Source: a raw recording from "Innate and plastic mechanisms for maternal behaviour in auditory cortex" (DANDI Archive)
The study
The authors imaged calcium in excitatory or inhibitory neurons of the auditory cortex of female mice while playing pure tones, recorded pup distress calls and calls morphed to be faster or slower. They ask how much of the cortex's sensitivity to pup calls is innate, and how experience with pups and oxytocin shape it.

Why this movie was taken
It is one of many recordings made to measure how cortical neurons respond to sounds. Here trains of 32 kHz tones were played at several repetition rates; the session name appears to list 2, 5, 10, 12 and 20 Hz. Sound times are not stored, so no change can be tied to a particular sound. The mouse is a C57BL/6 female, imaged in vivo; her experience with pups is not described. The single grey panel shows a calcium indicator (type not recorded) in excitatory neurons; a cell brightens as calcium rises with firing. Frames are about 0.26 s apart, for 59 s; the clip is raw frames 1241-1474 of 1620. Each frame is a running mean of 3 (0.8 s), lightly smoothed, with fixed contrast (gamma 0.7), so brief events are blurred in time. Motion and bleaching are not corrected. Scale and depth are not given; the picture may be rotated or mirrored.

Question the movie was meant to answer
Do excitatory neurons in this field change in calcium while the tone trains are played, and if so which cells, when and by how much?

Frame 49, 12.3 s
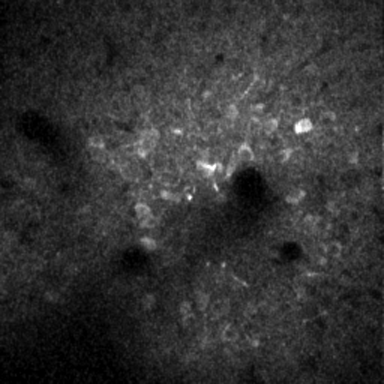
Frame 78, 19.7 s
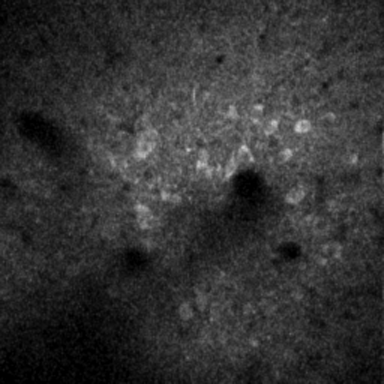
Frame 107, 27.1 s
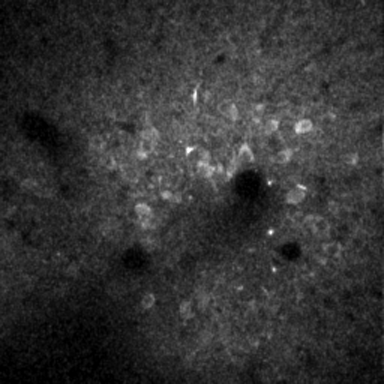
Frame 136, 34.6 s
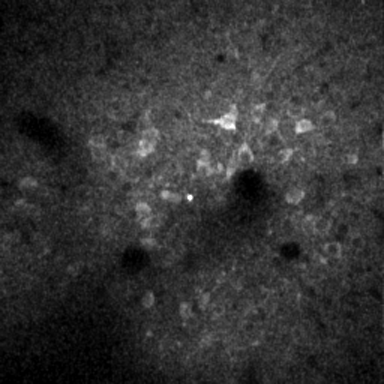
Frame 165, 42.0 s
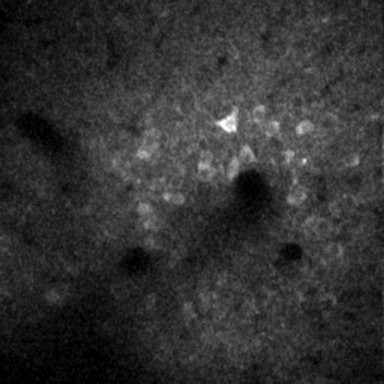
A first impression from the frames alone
The branched cell seems to fire about 1.5 to 3 s after the left-side joint rises, not at random. Frames and notes: the branched processes start to flare near 12.0, 23.5, 42.8 and 53.0 s. The left-side neuropil peaked near 10.2, 20.5, 41 and 51.5 s. Each flare therefore follows a joint rise by roughly 1.5 to 3 s, and three of the four lags are close to 1.5 to 2 s. No comparable flare follows the rises near 0.3 and 31 s. The notes treated this cell as independent of the 10 s rhythm. Inference: it could respond at the end of a train, respond late, or prefer only some repetition rates. Sound-offset responses are known in auditory cortex, but offset cannot be shown here. With four events and a pattern found after looking, chance is possible. Tissue shifts near 21.8, 42.0 and 52.2 s precede three of the flares, so a movement-linked signal is the main rival.

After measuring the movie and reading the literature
One branched neuron may respond late to sound
In a mouse's hearing cortex, four of six calcium flares of one branched nerve cell came about two to three seconds after a regular, probably sound-driven rise nearby, but two flares did not fit, and a search across the field finds cells this well timed by chance.

The tests that matter most do not support a sound-locked claim. When all regions are shifted together in time, a region as well timed as this cell appears in 39% of shifts. All six flares together give no significant phase locking (p=0.12), nor do the four in the sister recording (p=0.19), and adding smaller events removes it. The decisive test, the stimulus log with the full recordings, could not be run.

What is seen is solid. A branched neuron beside a large vessel flares at 12.0, 22.8, 42.6 and 53.2 s, about 1.6-2.3 s after left-side tissue peaks, and stays dark after the rises at 0.3 and 31 s. Thin processes light up sharply and decay slowly. Two further flares, at 54.8 (the largest) and 58.3 s, do not fit, so the count is 4 of 6.

The cycle itself is probably sound-driven: the field mean folds most strongly at 40 frames here and 20 frames in the pure-tone recording, as the frame counts suggest, and a left-side cell switches on within 0.3 s of the inferred times on five rises. That these times are sound onset is inference.

The same cell appears in the pure-tone recording, with lags of 2.1, 2.1, 1.6 and 3.6 s. Pooled, 7 of 10 flares fall 1.6-3.4 s after the grid (p=0.008), but the window came from the main clip; the sister alone gives 3 of 4, p=0.21, and between 0.04 and 0.12 for the two other windows.

Movement is not ruled out. Some shifts precede flares, many do not; the speed test was null, but planted movement-driven flares were found in only 15-48% of runs. An end-of-train response is disfavoured by the tone recording, with durations unknown.

Could processing make this? The 3-frame mean blurs onsets by about one frame (0.26 s) and can make them look early, but cannot create a 2 s lag or the flares. Rigid registration left displacements mostly under 1.7 px. The excerpt matters most: six of 40 trials, so a chance run of four is easy to select, and this is the main way the pattern could be produced.

The nearest opened paper reports echo responses after rhythmic tones (PMC5758803); offset responses are common. The source paper could not be opened. I claim one neuron with real flares, four of six late in the cycle; the cause is untested and random bursting is the likeliest reading.

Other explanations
1) Late, unreliable sound response (delay from onset): about 28%. For and against as above; lowered from 40% in my first draft because of the family-wise test.
2) Movement- or arousal-linked firing: about 22%. For: displacements near 42.0, 52.2, 55.6 and 58.1 s here and 35.1 s in the sister precede or overlap flares; sounds can trigger whisking (PMC13326863). Against: pre-flare speed is not unusual (p=0.23, 0.25), but planted flares that all followed movement were detected in only 48% (main) and 15% (sister) of runs, so this null is not evidence. Ten of 15 speed peaks here and 16 of 21 in the sister have no flare within 1.5 s. Raised from 15%.
3) End-of-train response: about 4%. A similar lag with pure tones argues against it; durations are unknown.
4) Focus, shift or averaging artefact: about 1%. Sharp processes brighten 68-166% with slow decay.

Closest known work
Nearest opened: PMC5758803 (passages): two-photon imaging, mouse A1 L2/3; 15.7% of neurons show echo responses after a rhythmic tone train, at expected tone times. Same: a subset of cells fires after rhythmic tones. Differs: anesthetized, known timing, lag set by the tone interval (2 s).
PMC5043382 (opened, passages): off-responses after 7 s but not 1 s tones, also two-photon. Same: activity after sound. Differs: known offsets.
PMC8057817 and PMC13725235 (opened, passages): offset responses in auditory cortex are common. Differ: known offsets; the latter used 500 ms sounds and took responses up to 0.8 s after onset.
PMC13326863 (opened, passages): whisking modulates a subset of auditory cortex neurons; sound-triggered whisking starts within 67-100 ms. Supports the movement rival.
PMC12953763 (abstract only): omission responses in TeA.
What would be left as new is a fixed 2-3 s delay in one cell after both trains and tones; it is not established here.

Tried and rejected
Product of two p-values is not itself a p-value; it is replaced by Fisher's method: best ROI 0.019, 1 of 122 ROIs below 0.02 against 1.1 expected by shifting.
Interval shuffle: with so few intervals it is uninformative. Focus-dip detector: one dip per clip, no sensitivity. Speed test: low power. Low-threshold ROI scan: mostly noise onsets.
Spot at (190,197): lags mostly 1.4-2.0 s in the sister but scattered here; not claimed.
Not run: stimulus-log alignment and the full 1620 and 1450 frames, not available. Repetition-rate preference: trial order unknown.

